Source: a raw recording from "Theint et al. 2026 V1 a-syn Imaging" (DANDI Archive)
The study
Lewy body dementias involve alpha-synuclein aggregates in cortical neurons and impaired visual perception. The authors inject primary visual cortex (V1) of Thy1-jRGECO1a mice with alpha-synuclein pre-formed fibrils, which seed aggregates, or a control solution, then image the awake mice through a cranial window over the following months. They ask how the pathology affects spontaneous and visually evoked activity.

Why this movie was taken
It is one of many recordings made to compare activity between treatments and over time. The awake, head-fixed mouse faces a black screen; no visual stimulus is given. Which injection it received and the time point are not stated. Two-photon imaging of upper-layer V1 shows jRGECO1a, a red calcium indicator that brightens in neurons and their processes when they fire; it does not report aggregates. Left: fluorescence, fixed contrast. Right: same field, rise above each pixel's 30th percentile (dF/F, black 0%, white +99%), more heavily smoothed; faint flickering grain is photon noise. The clip is 59.6 s (150 frames, 0.4 s apart), from the middle of a 3000-frame, 10 Hz recording; each frame averages 4 raw frames, so fast events blur. Frames were rigidly aligned; motion in depth remains, and bleaching is uncorrected. Pixels are 1.1 µm, each panel about 410 µm wide. The view may be rotated or mirrored.

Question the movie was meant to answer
Which neurons in this field are active without visual stimulation, how often, and how strongly?

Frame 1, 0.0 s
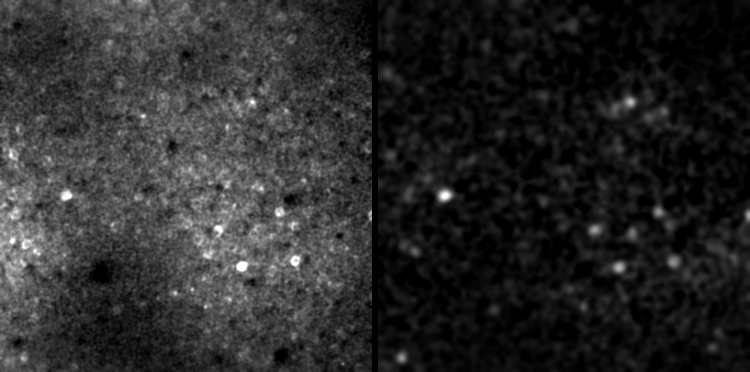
This is upper-layer primary visual cortex in an awake mouse, where pyramidal neurons, the main cells labelled by Thy1 lines, lie among dense dendrites and axons. When a neuron spikes, voltage-gated channels admit calcium, jRGECO1a binds it and brightens, then fades over hundreds of milliseconds as calcium is cleared, so each flash stands for a spike or, more likely, a short burst. With only a black screen to face, the cells are driven by recurrent cortical input, thalamic input and arousal or movement signals. The recording asks how sparse and strong this internal activity is; alpha-synuclein pathology might alter it, but this clip alone cannot show that.

At this moment activity is sparse. About ten cell-sized spots rise above baseline, one strongly and several modestly in a loose group, while most of the tissue is quiet. Some somata appear as rings because the indicator is largely excluded from the nucleus; the diffuse haze is neuropil, and the dark round gaps are probably blood vessels. One of the brightest somata in raw fluorescence shows only a moderate rise, so its brightness partly reflects high resting signal or expression. Because the clip opens mid-recording, these cells may already be partway through their transients.

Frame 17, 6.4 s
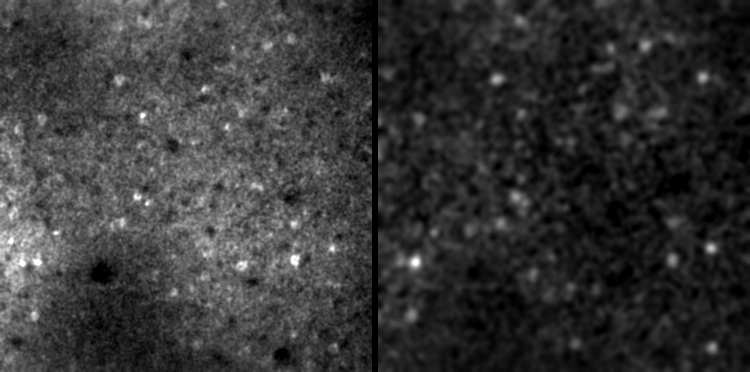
Different neurons take turns firing between brief lulls, and by 6.4 s activity has spread to many more cells at once. At 0.8–1.2 s the whole field, neuropil included, dims and the opening cells fade together; several return at 1.6–2.0 s, as if shared drive fell and recovered. The brightest opening cell dims with the rest, is bright again at 2.0 s and quiet by 3.2 s, so it fired at least two bursts. A member of the loose group that was modest at the start flares to the display limit at 1.6 s.

Another neuron bursts repeatedly: it is very strong at 3.6 s, weaker at 4.4 s, strong again at 4.8 s, near baseline at 5.6–6.0 s and raised once more at 6.4 s. A cell elsewhere flashes strongly at 4.4 s and has mostly faded by 5.2 s.

At 6.4 s well over ten scattered somata, most of them new, are up, and the neuropil between them has risen abruptly. That would fit a population-wide increase in input, perhaps from arousal or movement, though a small shift in depth could also bring some somata into focus.

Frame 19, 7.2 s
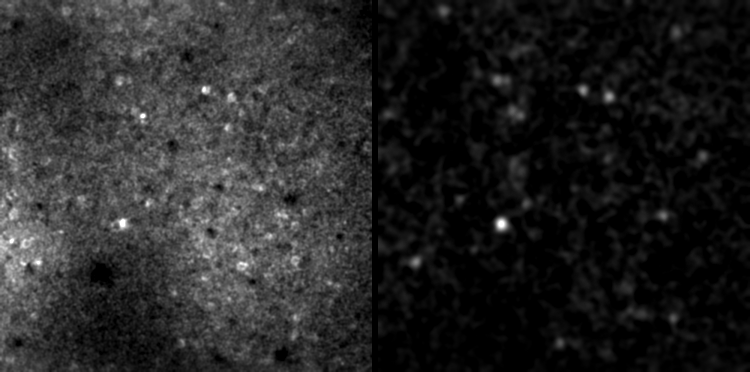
The population event peaks at 6.8 s and then collapses within one frame, leaving a few neurons firing strongly. Cells and neuropil are most broadly raised at 6.8 s; by 7.2 s most somata have faded and the neuropil has sunk with them, as expected if a brief wave of shared input has ended.

The decline is not uniform. At 6.8 s two neurons flare strongly, roughly 100 µm from the large dark gap, probably a vessel. One is the cell that burst repeatedly from 3.6 s; it was modestly raised at 6.4 s and is still bright at 7.2 s, so it probably fired a larger or longer burst. The other is back near baseline one frame later. In a separate pair about 30 µm apart, one soma brightens at 6.8 s and the other only at 7.2 s, so even cells this close are recruited at different moments.

The one-frame flash and the abrupt dimming are within the indicator's speed: in Thy1-jRGECO1a lines the signal halves in about 110–180 ms (PMC6181368). Brief bursts are therefore enough to explain them. Rings and dark gaps largely keep their places, so depth movement probably adds little.

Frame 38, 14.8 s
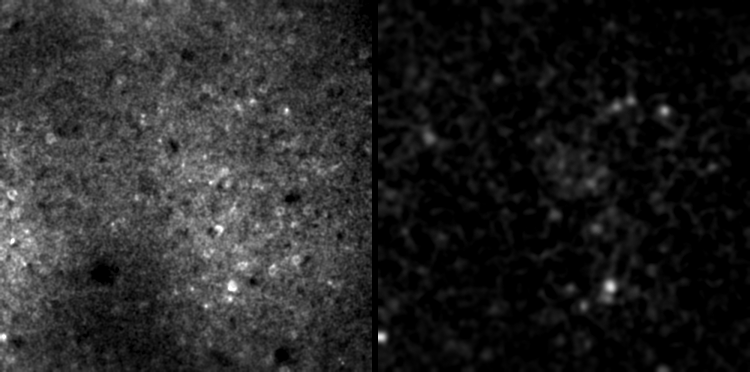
The network drops into a near-silent lull and then re-engages twice, each time with a different small group of neurons. About ten somata are modestly active at 8.4 s, but by 9.2–9.6 s none is clearly raised and the neuropil has sunk too. One soma fires strongly at 10.0 s, and by 10.4–10.8 s about ten are up over raised neuropil. That engagement collapses at 11.2 s to a few fading cells. Neuropil recovers from 12.0 s and is broadly elevated at 13.2–13.6 s. The sequence would fit brief withdrawals and returns of shared drive.

Participation is uneven. One soma modestly up at 7.2, 8.4 and 10.8 s fires much more strongly at 13.6 s, then fades by 14.8 s. Another, very bright at rest, is weakly raised at 8.4 s and peaks at 10.8 and 13.2 s, so it probably fires in repeated bursts.

By 14.8 s other somata lead, and a diffuse patch of neuropil about 70 µm across rises, perhaps from coactive dendrites or axons. The cells' rings and the vessel gaps show no clear shift over this interval, so depth motion is a weaker explanation.

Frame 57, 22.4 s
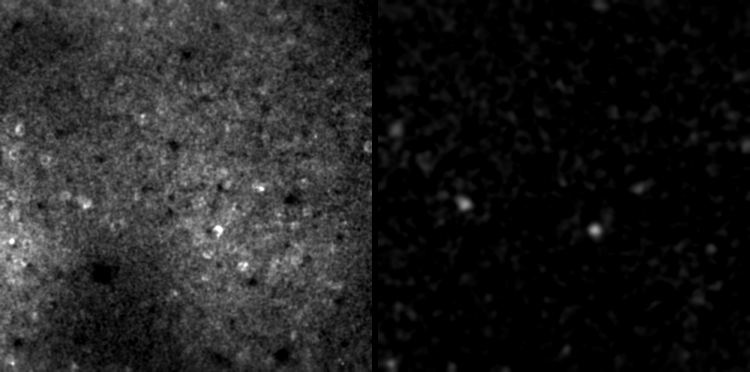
The network again falls nearly silent, then recruits about fifteen neurons almost synchronously before settling into small, changing groups. By 16.0 s the cells and the diffuse neuropil patch seen at 14.8 s have faded, leaving one faint soma. A handful rise at 16.8–17.2 s. At 18.0 s many scattered somata brighten within one frame over raised neuropil, two of them to the display limit, and by 18.8 s most have faded. So brief a wave would fit a pulse of shared input. Neuropil is low at 20.0 s, partly recovers at 20.8–21.2 s and sinks again at 22.4 s.

One neuron is modestly raised at 14.8 and 17.2 s, very strong at 18.0–18.4 s, near baseline at 20.0 s, modest at 20.8 s and strong again at 22.4 s, so it probably fires recurrent bursts. Another is raised at 18.0–18.8 s and again at 20.8–21.2 s. Some somata are very bright in raw fluorescence yet rise only modestly, perhaps because high resting signal shrinks their fractional change.

At 22.0 s two well-separated neurons fire strongly over quiet neuropil. By 22.4 s one has nearly faded and the other is declining while the recurrent neuron takes over, suggesting that strong firing can occur without a field-wide rise.

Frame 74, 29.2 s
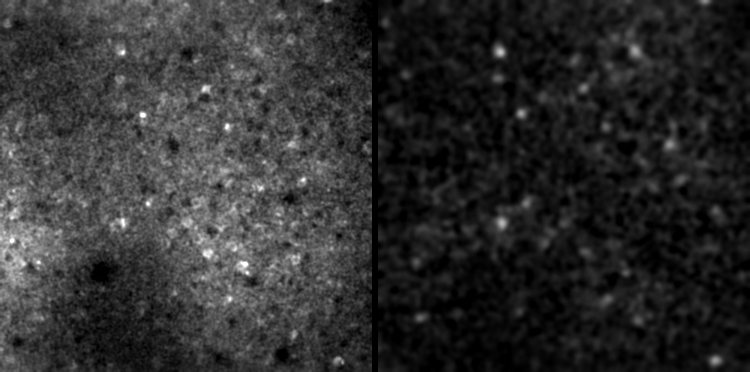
A new group of neurons builds up over about two seconds and then fades together, after which other cells take short strong turns. The recurrent neuron rising at 22.4 s peaks at 22.8 s and has faded by 23.6 s. The other neuron of 22.4 s falls almost to baseline at 22.8–23.2 s, then fires again and grows until 24.8 s. Two more are active with it from 23.6 s and another joins sharply at 24.4–24.8 s, which would fit shared recurrent drive. Over the next 0.8 s the group subsides, as expected when bursts end, and a different soma flares briefly at 25.6 s.

Repeat firing continues. A soma at the tissue edge is very strong at 23.6–24.8 s, weak at 25.6 s, absent at 26.0 s, strong at 26.4–26.8 s and gone by 28.0 s, suggesting two or more bursts. Between 27.2 and 28.4 s at least four other neurons reach strong rises one after another, and a member of the 24.8 s group returns at 28.0 s.

By 29.2 s many scattered, modest signals appear over raised neuropil. Many are small and sharp in the raw fluorescence and the tissue pattern changes slightly, so a small depth shift could account for some of this apparent recruitment.

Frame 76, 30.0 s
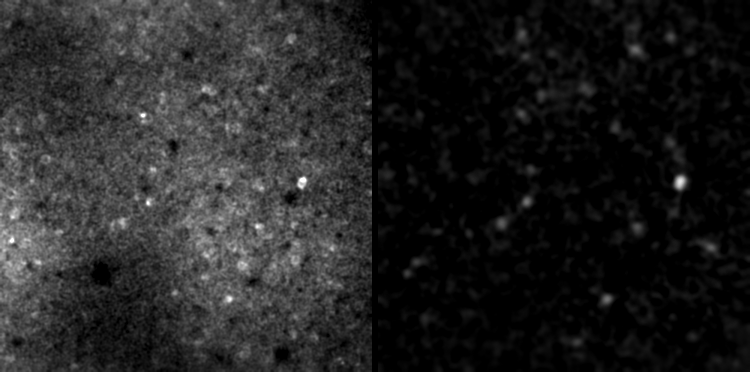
The broad, weak recruitment at 29.2 s collapses within 0.8 s, while one neuron fires strongly against a quieting background. This soma, beside a small dark gap that is probably a vessel, is only modestly raised at 29.2 and 29.6 s, then jumps by 30.0 s to the largest rise in the field. Its neighbours do not rise with it, so a burst driven by its own particular inputs is more likely than a field-wide surge.

Another neuron about 40 µm away is raised at 29.2–29.6 s and nearly back to baseline at 30.0 s, whereas a few spots stay modestly raised throughout. Because this indicator's signal halves within 200 ms in Thy1 lines (PMC6181368), a rise held for 0.8 s means continued firing, unless the spot is a fixed bright structure carried into the plane.

Neuropil sinks over the same interval, as expected if shared drive withdraws. Some sharp puncta seen at 29.2 s also dim, so a slight depth shift may have added to the apparent recruitment. The strong flare is probably real firing: the soma's ring is visible in the same place before it brightens.

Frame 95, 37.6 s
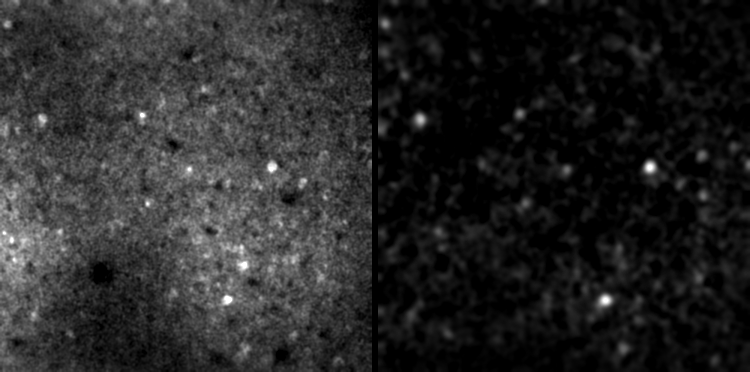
The network swings between broad engagement and near silence, with a largely different set of neurons leading each time. At 31.2 s many somata rise over elevated neuropil and two fire strongly. The neuron that flared at 30.0 s is back near baseline by 30.8 s but raised again at 31.2 s and stronger at 31.6 s, so it fires a second burst. By 32.4 s almost all have faded. Modest activity returns at 33.6 s. One neuron flares at 34.4 s, dips, and stays very strong through 35.2–35.6 s over quiet neuropil, again showing that a strong, sustained burst needs no field-wide rise. Broad, scattered recruitment follows at 36.4 s, as if shared drive waxes and wanes.

Some neurons recur or build up. A soma at the tissue edge is raised at 30.8–31.2 and 33.6–34.4 s and weakly at 35.2 s. Another near a probable vessel strengthens from 36.4 to 37.6 s while most companions fade, and a soma modestly raised at 30.0 s is now among the strongest.

From 36.4 s the pattern of rings and puncta changes across the whole field, most at 37.6 s, so the imaging plane has probably moved in depth and the 36.4–37.6 s turnover is partly uncertain.

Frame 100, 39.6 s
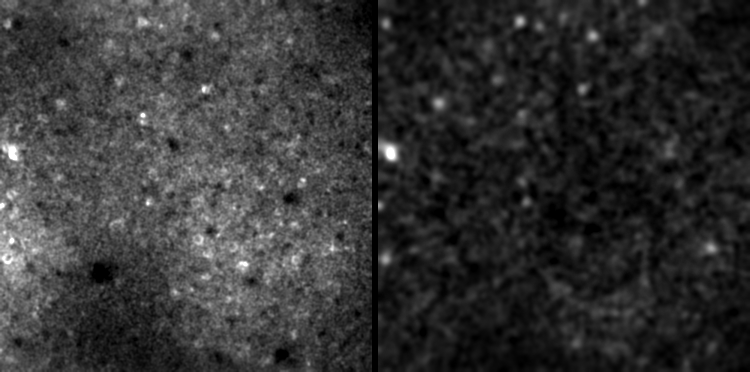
The network hands over from a few persistent neurons to a different leading cell as shared drive seems to return. Of the three neurons dominating at 37.6 s, one falls to baseline by 38.0 s. Another fades over about a second, slower than the indicator alone would, so its firing probably tailed off. The third, near a probable vessel, dips at 38.0 s but is stronger again at 38.4 and 38.8 s, suggesting a second burst. It fires while the neuropil is quiet, so its own inputs probably matter more than any field-wide surge.

At 39.2 s that neuron has dropped to less than half within one frame, as expected once a burst stops: in Thy1-jRGECO1a lines the signal halves in 110–180 ms (PMC6181368). The edge soma that fired at 33.6 s rises then and becomes by far the strongest at 39.6 s, when neuropil is broadly raised with several modest somata. This fits renewed recurrent or arousal-related input. The imaging plane is drifting back only partly over this interval, so some weak newcomers may be refocused cells, but the edge soma keeps its place and ring shape as it brightens.

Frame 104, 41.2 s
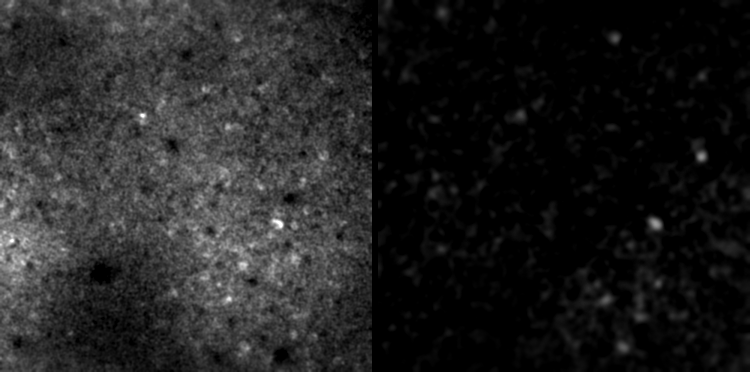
The shared engagement peaks at 40.0 s, breaks up and gives way to a lull by 41.2 s. At 40.0 s about fifteen scattered somata are up over neuropil at its highest since 6.8 s, as expected if common recurrent or arousal-related drive recruits cells in a brief wave. The edge soma has already fallen, and an adjacent cell about 11 µm away, faint at 39.6 s, flares at 40.0 s, so the two neighbours burst in succession. Several others fade through 40.4 and 40.8 s as firing tails off. A short curved signal at 40.4 s is probably a neurite, but lasts one frame.

By 40.8 s most somata and the neuropil have sunk. At 41.2 s nearly all the tissue is quiet, except for a weakly raised patch and two well-separated neurons. The stronger, beside a probable vessel, was near baseline 0.4 s earlier, so its own inputs probably triggered a burst.

The tissue pattern shifts slightly at 40.8–41.2 s and some sharp puncta thin out, so depth motion may add to the turnover.

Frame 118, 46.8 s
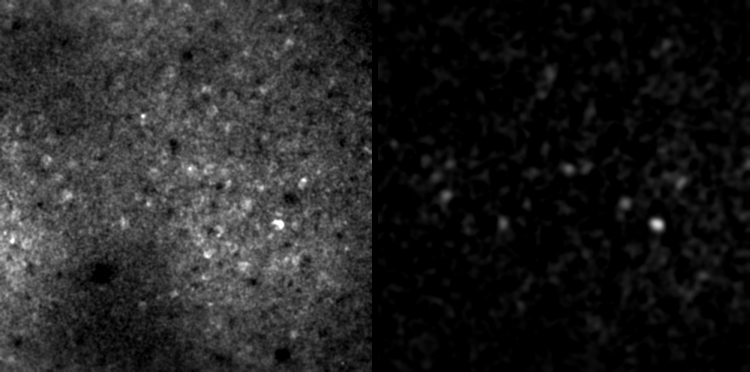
The network drops into the deepest lull so far, then recovers, and one recurrent neuron leads again. At 42.0 s a soma that was weakly raised at 41.2 s fires strongly, along with another at the tissue edge, while the neuron beside the probable vessel fades. From 42.8 to 43.6 s nothing is clearly active and fluorescence is about 11–12% below its usual level across the field. Because the display's baseline already includes ordinary ongoing neuropil activity, a real withdrawal of shared drive could sink below it. Rings and gaps stay in place, so depth motion is unlikely, but even the dark vessel gap dims in step, so a brief loss of light through the tissue remains possible.

Neuropil returns at 44.0 s and is raised at 44.4–45.2 s, when the vessel-side neuron is strong again. It weakens at 46.0–46.4 s and is strongest at 46.8 s over quieter neuropil, suggesting repeated bursts. A nearby soma is up at 44.8 s but peaks at 46.4 s, just when the vessel-side neuron is weakest, so the two do not simply share one drive. A short row of signals at 46.0 s may be adjacent somata or a neurite.

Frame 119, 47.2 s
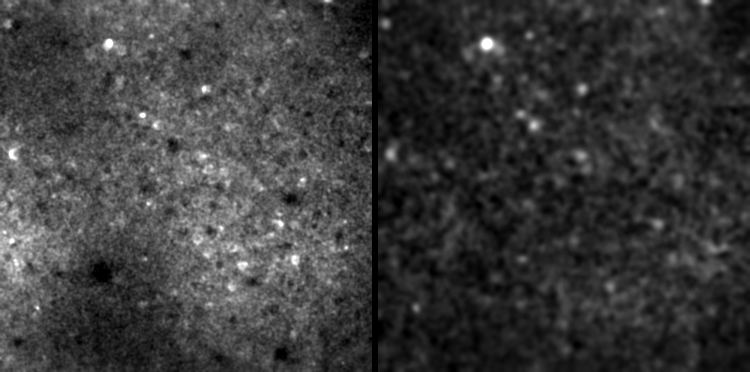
Firing passes abruptly from the recurrent vessel-side neuron to a different set of cells as the whole tissue brightens by about 15%, the largest step in the clip so far. Within 0.4 s that neuron falls to roughly half its former rise, and its nearby companion sinks into the raised background. A distant soma, undetectable at 46.8 s, becomes the strongest, several others rise moderately, and neuropil lifts almost everywhere. A new wave of recurrent or arousal-related drive could recruit these cells together, with the leading neuron firing a burst of its own on top. The vessel-side neuron's fall is no faster than indicator clearance after a burst.

Depth motion is probably a smaller factor. Some puncta become sharper and the tissue pattern shifts slightly, so weaker newcomers are uncertain, but rings and dark gaps keep their places and contrast, and a small shift would not easily brighten every region alike. The dark vessel gap brightens too, so out-of-focus neuropil or a brief change in light may contribute. The leading soma's jump is large enough to suggest real firing.

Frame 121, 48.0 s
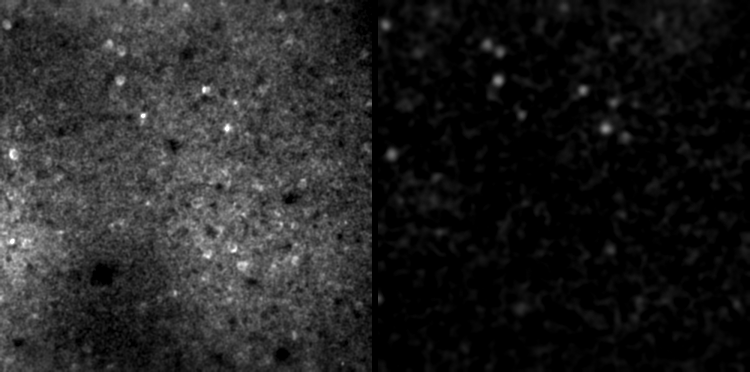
Two neighbouring neurons fire strongly one after the other, then the tissue drops back towards a lull. The soma that led at 47.2 s is still at least as bright at 47.6 s, which makes real firing more likely than a one-frame refocusing. By then its immediate neighbour, about 15 µm away and only modest before, has risen to match it, so the two may share input but burst at slightly different times. Neuropil is already sinking as this pair peaks, so the burst outlasts the broad engagement.

By 48.0 s both have fallen to a modest rise and again look like dim rings, as expected when calcium is cleared after firing ends. Another soma just beyond the pair and one farther away, already weakly raised, now stand out as modest signals, while the edge soma that fired at 39.6 s stays raised throughout, suggesting continued firing. The background has fallen to a low level, though not as far as at 43.2 s. The gaps and rings are as well registered here as anywhere in the clip, so most of this fall is probably a real end to firing.

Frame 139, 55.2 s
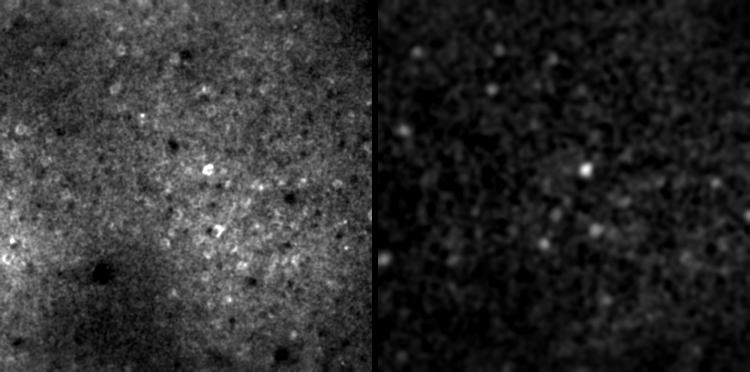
The network falls to a brief deeper lull at 48.4 s, then climbs out of it, and different neurons fire strong bursts in turn while the neuropil recovers. The plane shifts most at 49.2–50.0 s, when rings and puncta change across the whole field, so weak newcomers there are uncertain. By 50.4 s two neurons beside a probable vessel are strongly up with weaker companions. One is the recurrent neuron of 46.8 s, the other led at 37.6 s. The plane had already moved at 49.2 s while both were dark, so they are probably firing. Both are near baseline by 51.6 s. The first of the 47.2–47.6 s pair flares again at 50.8 s.

Other cells change over longer times. A soma at the tissue edge is modest at 52.8 s, very strong at 53.6–54.0 s and modest again at 55.2 s, and several others stay raised from 52.8 to 54.0 s, so these probably fired longer or repeated bursts. One soma is up at 49.2–49.6, 50.8–51.6 and 54.0–54.4 s with quiet gaps between, and is probably bursting recurrently.

At 55.2 s a neuron that also rose at 53.2 s leads over evenly lifted neuropil. Its weak neighbours suggest its own inputs drive this burst, on top of mild shared drive.

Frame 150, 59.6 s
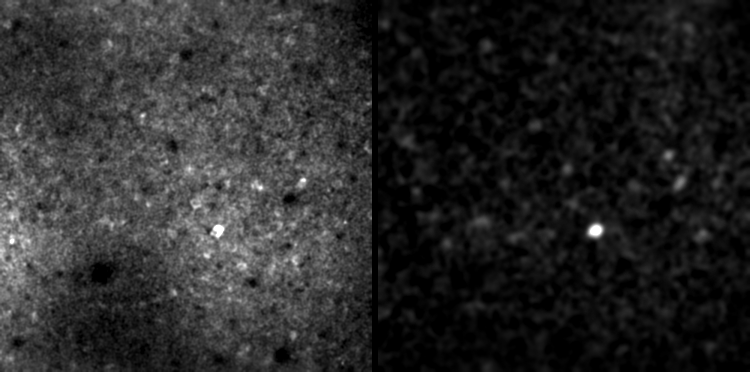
One neuron ends the clip with a strong, prolonged burst, after the 55.2 s activity has broken into brief, scattered signals. This soma, beside a small dark gap, is the recurrent neuron of 18.0 and 22.8 s. It is bright in raw fluorescence yet only modestly raised at 55.2 and 55.6 s, and near baseline at 58.0 s. By 58.8 s it reaches the display limit and remains there at 59.6 s. A thin straight process leaving it, probably a dendrite, stands out as it fires, as at its earlier bursts. Since this indicator fades quickly, a signal held for 0.8 s suggests sustained spiking. Neuropil stays low, so its own inputs probably matter more than shared drive. It stays bright with the surrounding pattern steady, so refocusing is an unlikely cause.

Other cells fire briefly. The 55.2 s leader fades by 56.0 s, is strong again at 56.4–56.8 s and gone by 57.6 s; the tissue around it does not shift, so this is probably a second burst. Two distant neurons then flare in turn, one at 58.4 s and the other at 58.8 s, and both have faded by 59.6 s.

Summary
Pyramidal neurons in awake V1 fire without visual stimulation, probably driven by recurrent, thalamic and arousal-related input. Calcium enters as they spike, and jRGECO1a turns each burst into a brief rise.

Activity stayed sparse and its leading cells kept changing. Many somata and the neuropil rose together around 6.4–6.8, 10.8, 18.0, 31.2, 36.4, 39.6–40.0 and 47.2 s, as if shared drive swelled. Lulls came near 0.8–1.2, 9.2–9.6, 42.8–43.6 and 48.4 s. Single neurons also burst while the neuropil was quiet, as at 22.0, 35.2 and 59.6 s.

Some neurons returned repeatedly. The soma beside a small dark gap that ends the clip fired about ten times, and a thin process, probably a dendrite, stood out with it. Adjacent cells flared in succession at 39.6–40.0 and 47.2–47.6 s.

The imaging plane moved in depth, most at 36.4–38.8 and 49.2–50.4 s, and did not fully return, so part of the later turnover may be refocusing. The lulls and broad rises mostly occurred without such a shift. No lasting trend in overall brightness was visible.

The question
Partly answered. Typically about five somata stand out per frame, ranging from none to about fifteen, scattered across the field. About four in five rises last 0.8 s or less. Roughly 180 sites rose at least 30% above their surroundings; about 60% did so more than once, though a few are puncta that brightened with the plane shift. The final soma was most frequent (0.0, 1.6–2.0, 12.8–13.2, 18.0–18.4, 20.8, 22.4–23.2, 30.8–31.6, 45.6, 52.4–52.8, 55.2–55.6, 58.8–59.6 s); the vessel-side neuron fired at 24.4, 41.2–42.4, 44.4–46.8 and 50.0–50.4 s. Rises range from barely above noise to beyond the +99% display limit, so the strongest are not measurable here. Exact rates need per-cell traces corrected for neuropil and depth motion. Calcium rises do not count spikes, and one clip of unknown treatment cannot reveal an effect of alpha-synuclein.

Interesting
1. Strong bursts occur with and without a neuropil rise. Quiet-neuropil bursts (22.0, 35.2, 59.6 s) may reflect cell-specific input, and broad rises (6.4, 18.0, 47.2 s) shared arousal drive; in other work noradrenergic and cholinergic axons in cortex track pupil changes on this seconds scale (PMC5105162). Whole-field swings of similar size occur in other recordings of this mouse, and even a vessel gap follows them, so an optical part is possible. Moderately sure of the contrast, unsure of the cause. Test: record pupil and running with a calcium-independent reference label, then correlate each soma with neuropil and behaviour.

2. Adjacent neurons peak in succession (39.6–40.0 and 47.2–47.6 s). They may share input or be connected, but the 47.2 s pair otherwise fire mostly apart, so coincidence is possible. Low confidence. Test: measure pairwise correlation and lag against distance over the full 10 Hz recording, then probe pairs with targeted photostimulation.

3. A few small, sharp puncta keep the same places from 0.0 to 59.6 s. The clearest brightens and dims slowly, in step with other spots and with changes across the whole field, as a fixed bright object carried through the focus would. In other work jRGECO1a accumulates in lysosomes (PMC4846379, PMC6181368), so some could be trapped indicator; small somata or dendrites cut in cross-section are alternatives. Low to moderate confidence. Test: take z-stacks, then stain for LAMP1; alpha-synuclein staining would show whether puncta relate to pathology.

